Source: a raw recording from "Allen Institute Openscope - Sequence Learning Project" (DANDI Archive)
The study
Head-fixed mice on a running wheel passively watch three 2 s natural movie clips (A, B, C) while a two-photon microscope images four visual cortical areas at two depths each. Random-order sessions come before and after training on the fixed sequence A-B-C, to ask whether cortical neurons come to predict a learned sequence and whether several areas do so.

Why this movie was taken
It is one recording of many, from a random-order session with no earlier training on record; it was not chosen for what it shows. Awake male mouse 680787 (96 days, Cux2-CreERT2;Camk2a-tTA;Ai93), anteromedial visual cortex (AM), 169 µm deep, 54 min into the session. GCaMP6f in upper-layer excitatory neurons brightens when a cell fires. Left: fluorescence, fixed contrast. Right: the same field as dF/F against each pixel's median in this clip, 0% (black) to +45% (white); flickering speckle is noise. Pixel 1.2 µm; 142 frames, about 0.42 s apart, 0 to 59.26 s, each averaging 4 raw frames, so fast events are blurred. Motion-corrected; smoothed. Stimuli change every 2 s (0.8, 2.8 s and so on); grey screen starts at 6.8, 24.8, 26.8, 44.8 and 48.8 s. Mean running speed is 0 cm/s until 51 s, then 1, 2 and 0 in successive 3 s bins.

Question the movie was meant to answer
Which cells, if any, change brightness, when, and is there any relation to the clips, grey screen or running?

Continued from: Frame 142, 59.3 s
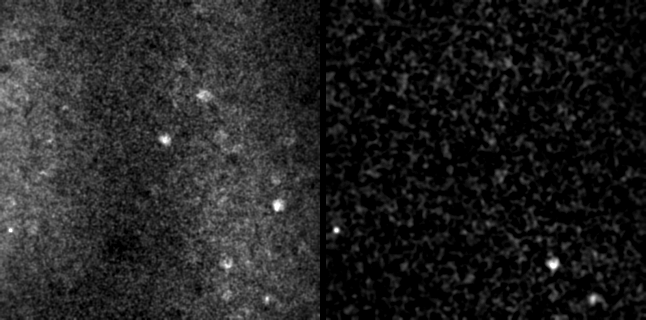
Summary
Cux2-lineage excitatory neurons in upper AM combine visual input with input from other cortical areas and their neighbours. When they spike, calcium enters and GCaMP6f brightens, then fades as the calcium is cleared. For most of this minute most cells stayed quiet while individual neurons took brief turns. Near-silence at 0 s gave way to short-lived groups at 4.2 and 7.6 s, single-cell transients, and another loose cluster at 34.5 s. Most signals stood out in a single 0.42 s sample, as a few spikes would produce. The busiest moment was 54.6 s, when about a dozen cells were raised together.

Two neurons with high resting fluorescence fired much more strongly. One filled its dendrites at 31.5 s, and its soma recovered by about 34.0 s. The other burst from 53.0 s and again near 54.2 s, during slow running, and reached near baseline only by 59.3 s. Back-propagating spikes probably carried calcium entry into both arbors. The second arbor's appearing, vanishing and reappearing fits two rounds of spikes with fast dendritic clearance: the soma brightened again with it, and most resting somata kept their form. Broad background rises near 41.6 and 47.1 s remain unexplained.

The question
The movie answers this partly. It clearly shows which cells change and when: the strongest are the two bursting somata (31.5 s; 53.0 to 57.6 s), with many briefer sources. Grey recruited no consistent group: the cells of 7.6 s did not return after the grey onsets at 24.8, 44.8 and 48.8 s. By the stimulus log, both bursts began within about 0.7 s of a clip A onset, but clip A was shown 14 times and each cell burst at only one of them. Active sources were more numerous during clip A even before the mouse ran (about 1.6 per sample against 0.5 to 0.8 for clip B, clip C and grey). Clip A came in runs, however, and allowing for that the difference is not secure, so it is a hint of tuning. Activity was highest from 54 to 57 s, during running at 2 cm/s (about six active sources per sample outside the arbors, against one before 51 s). That is one bout, overlapping clip A, and the 31.5 s burst occurred at rest, so running is not required and its influence remains unknown.

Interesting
1. Two of the three brightest resting somata produced the only arbor-filling bursts, and both burst repeatedly in a recording of the same field four days later. Strong expression, altered calcium handling (GCaMP can disturb L-type channels, PMC5904127) or unusual excitability could explain this. I am confident in the pairing, not the cause. Targeted electrophysiology and a second indicator line would test it.

2. Dendritic calcium disappeared within about 0.4 s while the soma stayed saturated, after the 31.5 s burst and twice after 53.4 s. In the later recording the same arbors light as the soma rises and can fall to under a tenth of their peak within one sample while the soma stays high, so fast clearance from thin processes is likely and motion is not needed; I am fairly sure. Fast volumetric imaging with unsaturated display and a calcium-insensitive reference dye would settle it.

3. A spot smaller than a soma lit at the same place at 12.6, 15.1, 18.1, 31.5, 39.5, 42.9, 47.9 and 58.4 to 59.3 s, without a fixed delay from clip onset. It may be one process or the cap of a cell that fires repeatedly. The recurrence is good, but its identity is uncertain. A z-stack and tracing to its parent soma would identify it, and repeated clips would test tuning.

